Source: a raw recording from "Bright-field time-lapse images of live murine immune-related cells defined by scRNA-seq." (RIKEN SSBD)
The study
Single live mouse cells were filmed in bright field, then isolated by an automated cell picker and profiled by single-cell RNA sequencing, which gave each cell its type. One set covers three cell lines (T cell, leukemia, hematopoietic progenitor), the other primary blood CD4+ T, CD8+ T and B cells.

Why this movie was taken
It is one of many, collected to pair label-free movies of single cells with a sequencing-based identity; it was not chosen for any event. This cell was assigned to the T cell line; the three lines were apparently imaged as a mixture (inferred from the file name). Nikon Ti2-E, 20x objective, one focal plane, 30 frames, 1 min apart, 0 to 29 min. No marker is used: grey levels are optical contrast and depend on focus. The crop is 32 x 32 µm (0.08 µm per pixel as shown, enlarged 4x from 0.32 µm pixels, so fine detail is interpolated). It appears re-centred on the cell in each frame, so travel across the dish cannot be read. Contrast is fixed; no frames were dropped or averaged. No treatment is recorded; medium, temperature and substrate are unknown.

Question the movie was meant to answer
What do the outline, shape and internal texture of this one cell look like over 29 min, and do they change?

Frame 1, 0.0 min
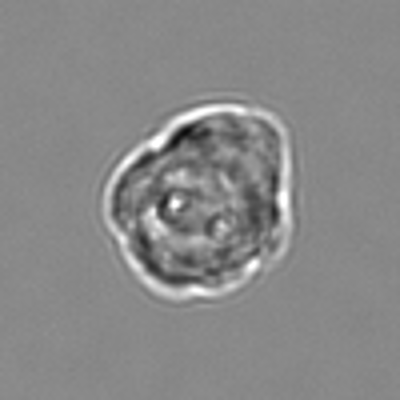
This is a single mouse T-line cell, a cultured lymphocyte whose shape reflects a balance between the contractile actomyosin cortex under its membrane, actin polymerisation that pushes lobes outward, and cytoplasmic pressure. In other lymphocytes that balance shifts within seconds to minutes, so the membrane can ruffle, bleb or polarise even without a stimulus. Inside, a large nucleus usually fills most of the cell, leaving a thin shell of cytoplasm with mitochondria and vesicles. With no label or treatment, the movie asks how much this cell, later typed by sequencing, remodels its surface and interior at rest over 29 min.

At the start the cell is intact and about 15 µm across, large compared with a resting blood T cell and in keeping with a growing, cycling line. Its cortex is not uniformly tensed: the outline is angular, with a broad lobe drawn out to one corner, shallow indentations between lobes, and a small, paler bulge low on one flank that may be a bleb or thin protrusion. Two compact bodies with bright centres and dark rims lie within a smoother central region, probably the nucleus, so they may be nucleoli; vesicles or lipid droplets above or below it would look similar. The continuous edge and textured interior give no sign of lysis.

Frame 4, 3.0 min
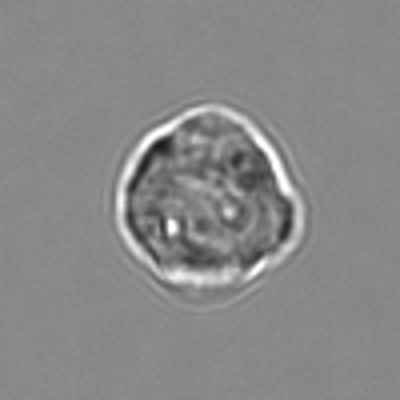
The cortex is remodelling within a minute or so without recorded treatment: one lobe is withdrawn and a new bulge forms elsewhere. The cell first pulled in its corner lobe and was nearly round by 2 min. The small pale bulge on its flank filled with textured cytoplasm by 1 min and then largely smoothed into the outline, so it was a real protrusion. Between 2 and 3 min a smooth, pale cap about 1 to 2 µm deep appeared along the lower edge, outside a bright band that probably marks the earlier cell boundary. Its rounded shape and lack of granules suggest a bleb, where pressure lifts membrane off the cortex before organelles enter; a thin actin-driven lamella could look similar.

The two bright bodies persist, but the line joining them has turned by roughly 40°. The nucleus may be rotating as the cortex deforms, which would fit nucleoli, but their spacing also rises from about 4.2 to 5.7 µm in the first minute and falls to about 4.7 µm by 3 min. A nucleus turning in the plane would keep that spacing constant, so either it also tilts or these are vesicles drifting separately.

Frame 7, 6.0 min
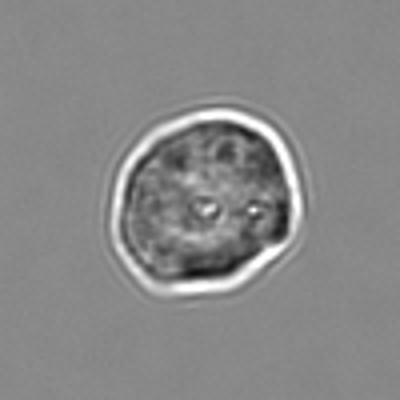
The cortex has taken back the pale cap and is now reshaping other parts of its edge, so the cap was a short-lived protrusion, not the start of stable polarity. By 4 min it is gone and the cell is about 1 µm shorter along that axis. The new margin lies near the bright band that marked its base, which favours withdrawal over granular cytoplasm flowing in. Recovery within a minute fits a bleb whose membrane regains a contractile actomyosin layer: in cytotoxic T cells made to bleb by lowering Arp3, blebs expand over about 19 s and retract over about 32 s (PMC7028084). The unaltered T cells in that study made lamellipodia and no blebs, so a thin lamella remains a real alternative. The side lobe then smooths out, and by 6 min the neighbouring edge is flattened and slightly indented, probably by locally uneven cortical tension.

Between 4 and 5 min both bright bodies shift about 2 µm in the same direction relative to the outline, keeping their spacing. They were probably carried together by the nucleus or surrounding cytoplasm. By 6 min their apparent spacing falls from about 4.6 to 3.7 µm: tilting of the nucleus could foreshorten it, but independently moving vesicles remain possible.

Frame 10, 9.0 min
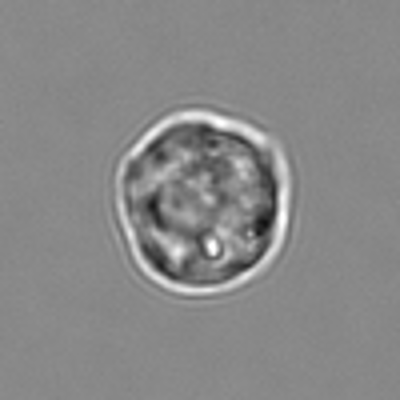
The cortex keeps making and withdrawing lobes, still without settling on a front or rear. At 7 min a pale cap rises on one flank and is gone a minute later, while the lower corner swells and by 8 min is a blunt lobe beside a flattened, slightly concave edge. By 9 min that lobe too is withdrawn and the cell is nearly round, about 1.5 µm narrower than at 6 min. Probably actomyosin contraction pulled it in, and the cell became taller rather than losing volume, though one focal plane cannot show this.

Inside, the larger bright body shifts about 3 µm toward the lower edge and looks elongated, while the smaller one appears as a cluster of fine granules at 8 min. At 9 min the larger body sits at the margin of a smoother, rounded domain that may be the nucleus. This weakens my earlier nucleolus reading: lipid droplets or vesicles carried by moving cytoplasm now fit better, although focus changes could alter their shape.

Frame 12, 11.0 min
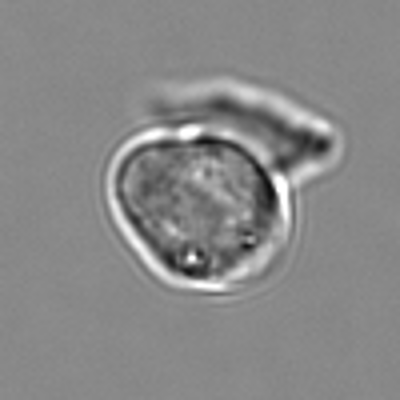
The cell has probably thrown out a broad, thin membrane sheet, by far its largest protrusion so far. At 10 min only a faint film shows outside the upper margin; by 11 min a wing about 16 µm long reaches 4 to 5 µm beyond the body. Its angular shape and lack of granules suggest an actin-driven lamella or ruffle rather than a rounded, pressure-driven bleb. One end is blurred, so it probably rises out of the focal plane. A neighbouring cell or debris drifting in is less likely, given the earlier film and the contact at the cell edge.

The body reshapes too: a deep cleft indents the lower flank at 10 min, then straightens by 11 min as a shallow pale cap forms nearby. The bright bodies separate from about 3.3 to nearly 5 µm, and the larger nears the cortex, further favouring vesicles or droplets over nucleoli. Both lie opposite the sheet, a possible hint of polarity that needs to persist to count.

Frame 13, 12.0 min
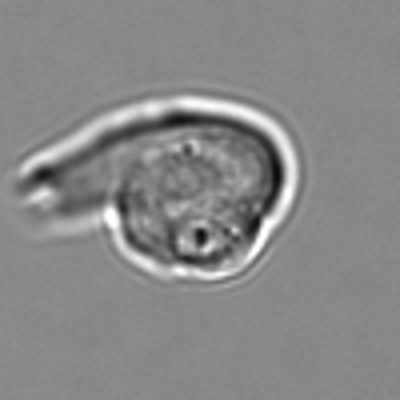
The cell has shifted its sheet to another part of its edge within a minute, so the site of protrusion is moving faster than a stable front would form. The part over the upper right flank is gone as a separate wing. A blunt, smooth flap now reaches about 8 µm past the opposite flank, and its upper margin runs unbroken into the cell outline, making a neighbouring cell or debris less likely still. Actin assembly probably spread sideways along the margin while the older part withdrew or cytoplasm filled it; one-minute sampling and re-centring cannot separate these.

The bright bodies stay near the lower cortex, so the cell did not simply turn the flap around with it in the plane. Their spacing falls from about 4.7 to 2.6 µm. The larger now has a dark centre in a pale ring while the smaller stays bright, so it has probably moved vertically. Independent movement again favours vesicles or droplets, and the roaming flap weakens the polarity hint.

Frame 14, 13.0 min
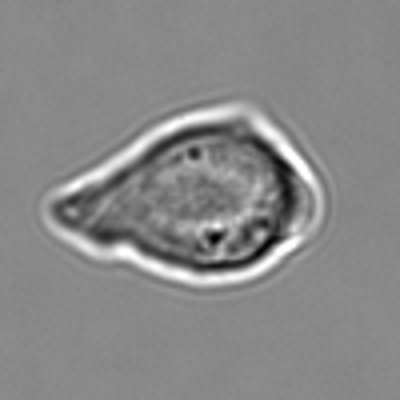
The cell has merged its flap into the body, making a teardrop about 22 µm long, while pushing out a new protrusion at the opposite end. The notch at the flap's base has opened into a shallow bend and the blurred tip is now sharp, so the flap probably settled into the focal plane as cytoplasm widened its base. A smooth, pale cap about 2.5 µm deep bulges beyond the dark cortical band at the other end; a bleb or thin lamella would both fit. The taper could be the start of a rear tail with the cap as a front, as in crawling lymphocytes, but re-centring hides any travel and earlier caps lasted only a minute.

The interior is clearer: granules ring a smooth, oval central region, probably the nucleus. Both tracked bodies sit at its edge, now about 3.9 µm apart, and a third compact dot near the upper cortex has darkened. That position again favours vesicles or droplets over nucleoli.

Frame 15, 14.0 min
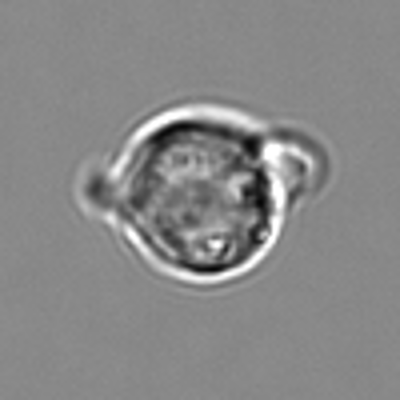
The cell has pulled its tapered end back into a nearly round body, probably by actomyosin contraction of the cortex. Within a minute the main body shortens to about 14 µm with little change in width, so its projected area falls. It probably became taller rather than losing volume, and the tapered arm is reduced to a blurred knob about 3 µm across, raised or lowered out of focus.

At the opposite end, the pale cap has been replaced by a rounded protrusion reaching 3 to 4 µm past the body, further up the same flank. Its smooth, granule-poor outline could be a bleb inflated by the contraction, or a folded lamella partly out of focus. The knob and protrusion still lie at roughly opposite ends, so the polarity hint survives but remains unproven.

The larger vesicle- or droplet-like body turns from mainly dark to bright while staying about 4 µm from the smaller one, so vertical displacement is likelier than a change in the body itself.

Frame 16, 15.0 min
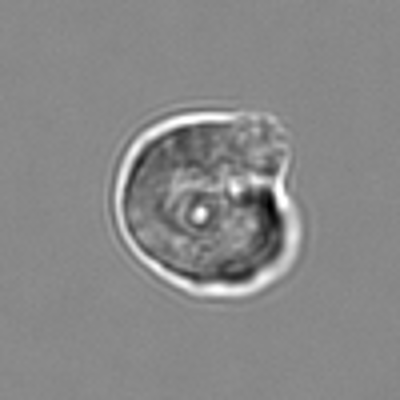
The cell has taken its left-hand knob fully back into a smooth, rounded flank, so the possible rear tail is gone and the polarity hint weakens. At the other end, the smooth protrusion is replaced at nearly the same corner by a shorter, broader lobe full of fine granules. Cytoplasm probably flowed into it as the cortex drew it in, although a ruffled sheet folding back over the body could look similar. Its margin lacks the strong rim seen elsewhere, which suggests a thinner edge or one at another height. A notch below it continues inward as a sharp band, probably a membrane fold or a furrow between lobe and body.

The larger bright body now appears about 2.5 µm further inward, close to the cell centre and ringed. If the nucleus still lies there, this vesicle or droplet is probably above or below it. The smaller body cannot be followed confidently: a bright spot at the fold's inner end may be it or part of the fold.

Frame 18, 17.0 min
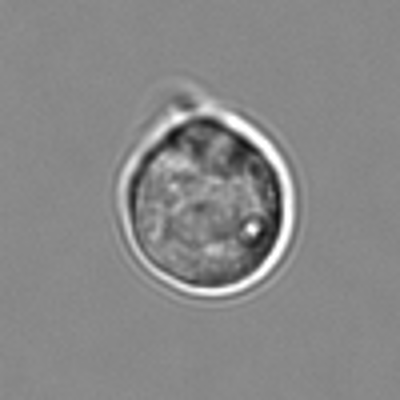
The cortex has taken back its granular lobe and rounded the cell up, probably by contraction, and is already protruding elsewhere. By 16 min the lobe is gone, leaving only a shallow dent with a faint, out-of-focus film outside it. By 17 min that flank is smooth and the body is about 14 by 15 µm, while a blurred knob about 2 µm high sits on the opposite side of the upper pole. It could be a new bleb or ruffle above or below focus; whether the film moved there is unknown. The protrusion site has moved again, arguing against a stable front.

Between 15 and 16 min the larger body and the bright spot at the fold shift together by nearly 2 µm, keeping their spacing near 3.5 µm, so the spot was probably the smaller body, carried by the same cytoplasm. At 17 min one bright body remains, close to the right-hand cortex. It is probably the larger; the smaller has likely left focus, although swapped identities are possible. The fold's inner band outlasts the notch, then disappears.

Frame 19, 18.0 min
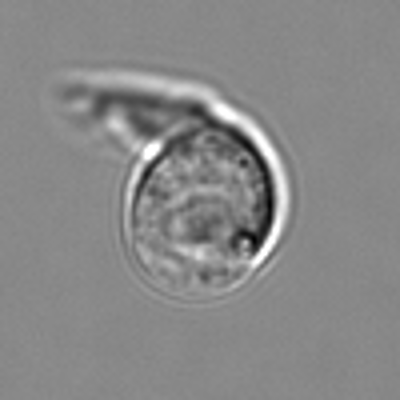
The cell has put out another broad sheet, and the 17 min knob now looks like its base or early tip rather than an isolated bleb. In one minute a tapering wing appears where the knob stood, reaching 8 to 9 µm past the body. Its upper margin runs straight into the cell outline, so it belongs to this cell. Fast actin assembly could extend it, but a sheet already standing above or below focus may also have swung into view; its blurred tip fits either. The body's own contour still crosses the base faintly, so bulk cytoplasm has probably not filled it.

The body narrows by about 1 µm. On the opposite side, the strong rim stops abruptly and a thin-edged, granular cap takes its place, echoing the opposed flap and cap at 13 min. That could mean brief polarity or pressure escaping at a weak cortex.

The larger body moves about 1.4 µm to the cap's edge and becomes a dark crescent, probably changing height again.

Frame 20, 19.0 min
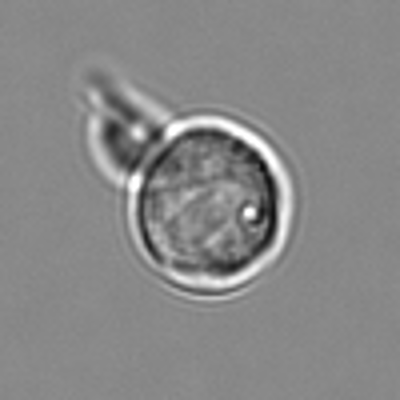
The cell has rounded its main body again while keeping its protrusion, which has gathered from a broad wing into a narrower, compound stalk. The cap opposite is gone after about a minute: a strong rim again runs along that flank and the body is roughly 1 µm shorter, probably because actomyosin contraction restored tension there. This favours a brief escape of pressure over a stable front.

The protrusion's attachment has shifted about 3 µm along the margin. It now has a rounded lobe beside a blurred finger reaching about 8 µm out, and the body's contour still crosses its base. A lamella folding or partly collapsing is likely, although a tilting sheet would look similar. It has persisted since 17 min, so it could also be a rear tail, but no travel can confirm that.

The larger body moves about 2.5 µm away from the lost cap and brightens, probably carried by displaced cytoplasm and changing height. A bright spot in the protrusion may be a vesicle or a membrane fold.

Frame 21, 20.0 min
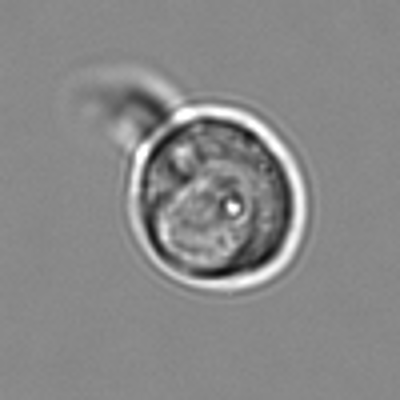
The cell is drawing part of its protrusion back while the main body relaxes into a wider, smoother round. The rounded lobe beside the stalk is gone, leaving a blurred, curved flap still reaching about 7 to 8 µm out from a base 4 to 5 µm wide. The lobe's membrane and cytoplasm have probably been taken in, though tilting of the flap out of focus could also hide it. The body is about 1 µm wider and longer; lower cortical tension, with the cell settling flatter, would fit better than a rapid gain in volume, and a small focus shift could contribute.

A rounded domain about 8 µm across is now clearly outlined, off-centre and away from the protrusion, and is probably the nucleus within a granular cytoplasm. The larger bright body has moved about 2 µm inward, inside that outline; its earlier visits to the cortex suggest a vesicle or droplet above or below the nucleus. A new bright spot near the flap's base may be material returned from the lobe.

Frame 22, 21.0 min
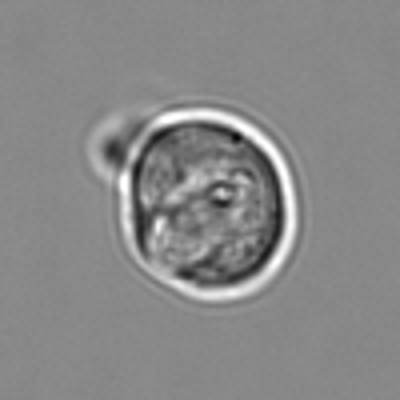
The cell has withdrawn most of its long flap, leaving a short, rounded knob at its base. In one minute the reach falls from about 7 to 8 µm to 3 µm, with the knob lying lower on the same flank. Actin disassembly and cortical contraction probably drew the membrane in, although a faint film beyond the upper margin means that part may simply have tilted out of focus. The end of this protrusion, after about four minutes, weakens the rear-tail reading.

The body lengthens only slightly, but its lower-left margin flattens and loses its dark inner band, so the cortex is probably weaker or thinner there, or lies at another height. The nuclear outline blurs into granular cytoplasm, and the bright spot near the flap's base is lost; cytoplasmic mixing or a focus shift could explain both. The larger body moves about 1.6 µm relative to the cell and dims within a dark ring, again fitting a vesicle or droplet changing height.

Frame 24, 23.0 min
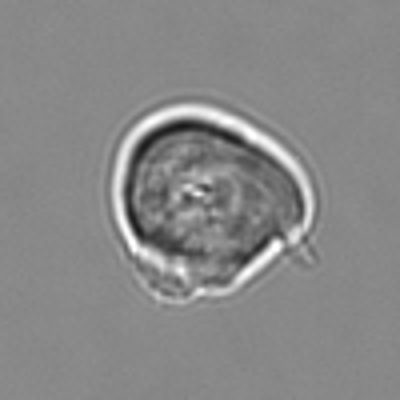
The cell has pushed bulk cytoplasm into a large lobe and taken it back within about two minutes, so even a big, filled protrusion does not fix a front. At 22 min the left knob is gone and a blunt lobe about 10 µm wide reaches roughly 5 µm past the upper pole. Its granular texture, and a body contour that fades across its neck, fit cytoplasm flowing in more than an empty sheet. The larger bright body sits near the neck, perhaps drawn there by that flow.

By 23 min the cortex has closed smoothly over the site, probably by contraction, and the body is broader, about 16 µm across. A thin-rimmed granular lobe now protrudes on the opposite side, near the margin that looked weak at 21 min; the rim was restored there at 22 min, so a lasting weak spot is uncertain. Beside it the edge is taut and straight, ending at a gap with a tiny spike, perhaps a filopodium or membrane fold. The bright body moves back nearly 3 µm, again suggesting cytoplasmic transport.

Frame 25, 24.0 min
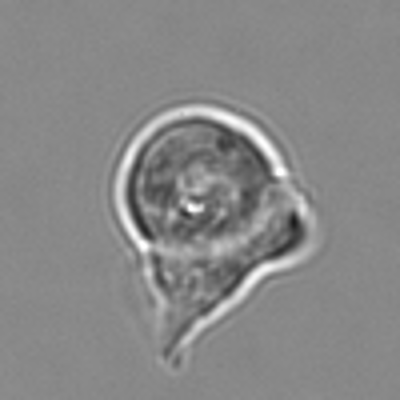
The cell has rounded its main body and spread a broad, thinner apron of cytoplasm from its lower-right side, giving it two regions at once. The 23 min lobe and the straight edge beside it have merged into this apron, which tapers to a forked tip about 10 µm beyond the body and has a blunt corner on the right. Unlike the earlier smooth wings, it contains granules, so cytoplasm probably followed actin-driven spreading within the minute, perhaps pushed by contraction of the narrowing body, now about 13 µm across.

The strong rim stops at both edges of the apron, while a pale arc continues the body's curve between them, probably the step from thick body to thinner sheet. The free margin bows inward between the corners, as membrane does under tension between anchored points, though adhesion is unproven. The tip could be a trailing tail or a narrow protrusion.

The bright body moves only about 1 µm toward the apron and stays in the rounded part, so the cell's bulk did not follow.

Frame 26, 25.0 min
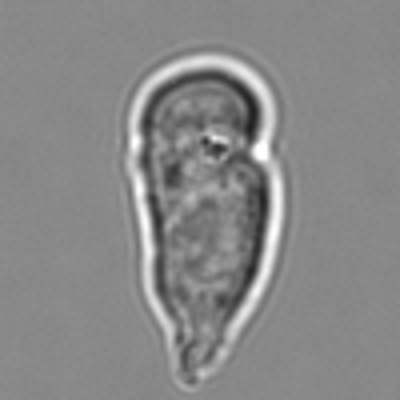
The cell has moved its bulk into the apron, becoming a filled, elongated body about 26 µm long and 11 µm wide. The pale arc between thick body and thin sheet is gone, and a strong rim now runs down both flanks, so cytoplasm has probably thickened the apron while contraction narrowed the rounded part. The bulk therefore followed the sheet about a minute after it spread.

A deep notch on the right and a slight kink opposite mark a shallow neck between a rounded head and the larger tapering part. In crawling lymphocytes, a contractile ring can squeeze the cell in this way; a fold left at the old apron edge could look similar. Division is less likely, since the neck is lopsided and follows minutes of protrusion. The bright body, now mainly dark, lies level with the neck, but it is still about 7 µm from the rounded pole, much as before, so it does not itself show flow through the neck.

The narrow, folded tip persists, probably as a gathered tail or remnant of the sheet. Polarity is clearer now, but which end leads remains unknown.

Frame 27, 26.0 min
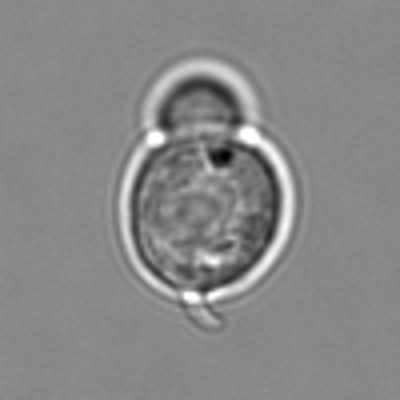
The cell has pulled its long taper into a rounded body about 14 µm across, while a two-sided neck now sets off the head. The notch on one flank has gained a matching one opposite, which favours a contractile actomyosin ring over a fold left at the old apron edge. The head has shrunk from about 11 to 8 µm wide, so its cytoplasm may be passing through the neck into the body. It also looks smoother, but its softer rim puts it at another height, where granules would blur anyway.

The bright body, now fully dark, was level with the notch and lies about 1.5 µm past the neck, on the body side. It is still about 7 µm from the head's pole, however, so the neck may have slid toward that pole rather than the contents streaming past it. The head could instead be a bleb raised by body contraction and already retracting, since blebs shrink too. Division remains unlikely, as the two parts are very unequal and a rounded domain, probably the nucleus, lies within the body.

At the far end, the folded tip is reduced to a bent stub about 3 µm long, probably leftover membrane. The axis persists, but the lead end is still unproven.

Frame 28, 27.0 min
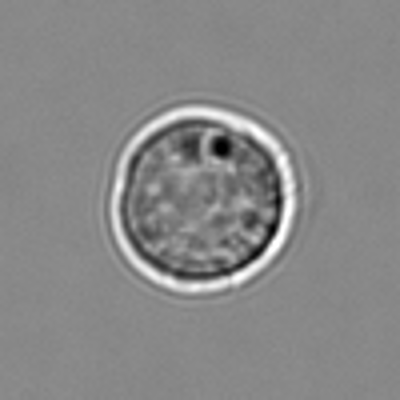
The cell has taken both its head and its tail stub back into a nearly circular body, so the head-neck-body axis has collapsed within a minute. The body widens from about 14 to 15 µm and no fragment lies nearby, which argues against division or pinching off and fits the head's cytoplasm rejoining the body, whether squeezed through the neck or drawn back as a bleb. The contractile ring, if that is what made the neck, either relaxed or slid off the head. Fairly even cortical tension would then pull the cell round, and a strong rim now encloses almost all of it. The polarity that looked clearer at 25 min was therefore brief, lasting only two or three minutes.

The dark body stays near the former neck, now rounder and about 2 to 3 µm from the edge, still fitting a vesicle or droplet. The bright patch near the stub has gone, so it was perhaps folded membrane at its base. Small breaks in the rim and a faint film on the right may be leftover folds or a new thin protrusion.

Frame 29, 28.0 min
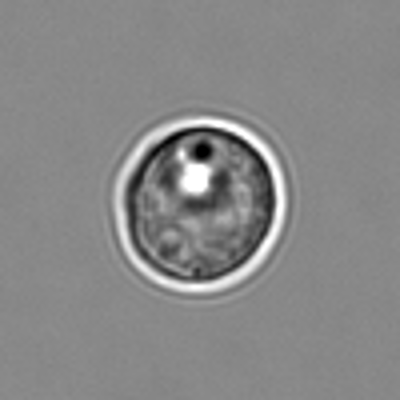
The cell has rounded up further, probably because contraction across the whole cortex has drawn in its last folds. It is about 1 µm narrower along both axes, and the breaks in the rim and the faint film on the right are gone, leaving only a slight shoulder on the upper-left flank. As in earlier contractions, it probably became taller rather than losing volume.

A very bright feature about 2.5 µm across, with a dark surround, has appeared just inward of the dark body. With no protrusion left at the side, it may be a knob or bleb pointing up or down from the cell, its curved surface focusing light like a lens. A vesicle or droplet moving vertically, perhaps the smaller body lost at 17 min, or a new vacuole would look similar.

The dark body persists about 2.3 µm from it, so the bright feature is not simply that body changing contrast. It has moved about 1.5 µm along the cortex, probably with the cytoplasm.

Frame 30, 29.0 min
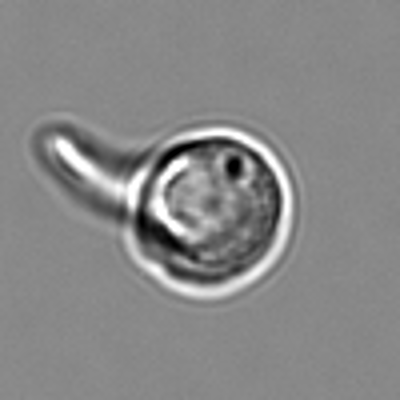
The cell breaks its brief rounding with a curved, finger-like protrusion about 8 to 9 µm long, while its body stays about 13.5 µm across. The very bright central feature of 28 min is gone. It may have been this finger, or its root, seen end-on before it tipped sideways: both have a bright core in a dark surround. But the finger now leaves the outline about 5 µm from where that feature sat, so a vacuole or vesicle that left focus is not excluded, and new actin-driven extension within the minute would also fit. The finger's bright core and soft edges suggest a rod of cytoplasm out of focus.

Inside, a bright arc now borders a rounded, finely textured domain facing the finger's base, perhaps the nuclear edge, a membrane fold or the root of the finger above or below the body. A dark wedge and shallow notch beside it suggest uneven cortex. The dark body moves about 2 µm away from the finger's side, so bulk flow into it is not evident.

The cell thus ends intact and still remodelling: protrusions recur and usually retract within minutes, with no lasting front shown. Whether it crawled remains unknown.

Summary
This T-line cell repeatedly reshapes its surface, probably through competition between actin assembly, cortical contraction and cytoplasmic pressure. From 0 to 9 min it formed small lobes and pale, bleb-like caps, most of them lost within a minute or so. Broad sheets followed at 10–12 min and 17–20 min. Between them the cell became a teardrop (13 min) and rounded up again (14–17 min).

At 22 min cytoplasm filled a blunt lobe that was gone by 23 min. The largest change began at 24 min, when a granular apron spread from a rounded body. By 25 min the bulk had entered it, making the cell about 26 µm long. A two-sided neck formed at 26 min, then everything rounded up at 27–28 min. The cell ended with a curved finger at 29 min.

The interior was carried along: a refractile body, probably a vesicle or droplet, changed place and height. The cell stayed intact, with no division or lasting front seen.

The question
The movie answers clearly that outline and shape change, and only partly how the interior changes. The outline goes from an angular lump about 15 µm across (0 min) to a body with a flap (12 min), a round body with a wing (18 min) or apron (24 min), and a smaller round body with a finger (29 min). Near-round states recur at irregular intervals (2, 4, 9, 16, 27–28 min), so the cell keeps returning toward a sphere. The excursions from it grow, however: its longest dimension stayed at about 15 to 17 µm through 10 min and exceeded 18 µm in 13 of the 19 later frames. Nothing recorded explains that shift.

Granules, a smoother domain that is probably the nucleus, and a refractile body rearrange, but height changes in one focal plane confuse texture with position. Volume and travel cannot be judged. Three other T-line cells filmed the same way stayed below about 17 µm in every in-focus frame, from nearly still and round to lobed, whereas one leukemia-line cell threw out sheets and tails throughout. This cell is therefore at the active end of a very small sample, and large sheets are not peculiar to the T line.

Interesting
1. Cytoplasm may pass through a contractile neck. At 25–26 min the head narrowed from about 11 to 8 µm as a two-sided neck formed, and the neck ended up on the other side of the refractile body. That body stayed about 7 µm from the head's pole, so the neck may have slid along the cell, or the head may have been a retracting bleb. Low confidence in both flow and ring. Film labelled myosin II in three dimensions, with and without blebbistatin.

2. Opposite sides may be coupled. Flap or wing and pale cap faced each other at 13 and 18 min, which could mean pressure escaping at a weak cortex or brief polarity. Low confidence: two cases, sampled each minute, while blebs in T cells with reduced Arp3 rise and fall in under a minute (PMC7028084). Film actin and a membrane marker every second or two, test the angles between protrusions across many cells, and inhibit Arp2/3 or myosin II separately.

3. One refractile body seems to persist, switching between bright and dark and usually moving no more than about 3 µm per minute. It could be a lipid droplet or large vesicle. Fairly sure it is not a nucleolus, less sure it is always the same body. Use BODIPY, LysoTracker and a DNA dye with z-stacks.

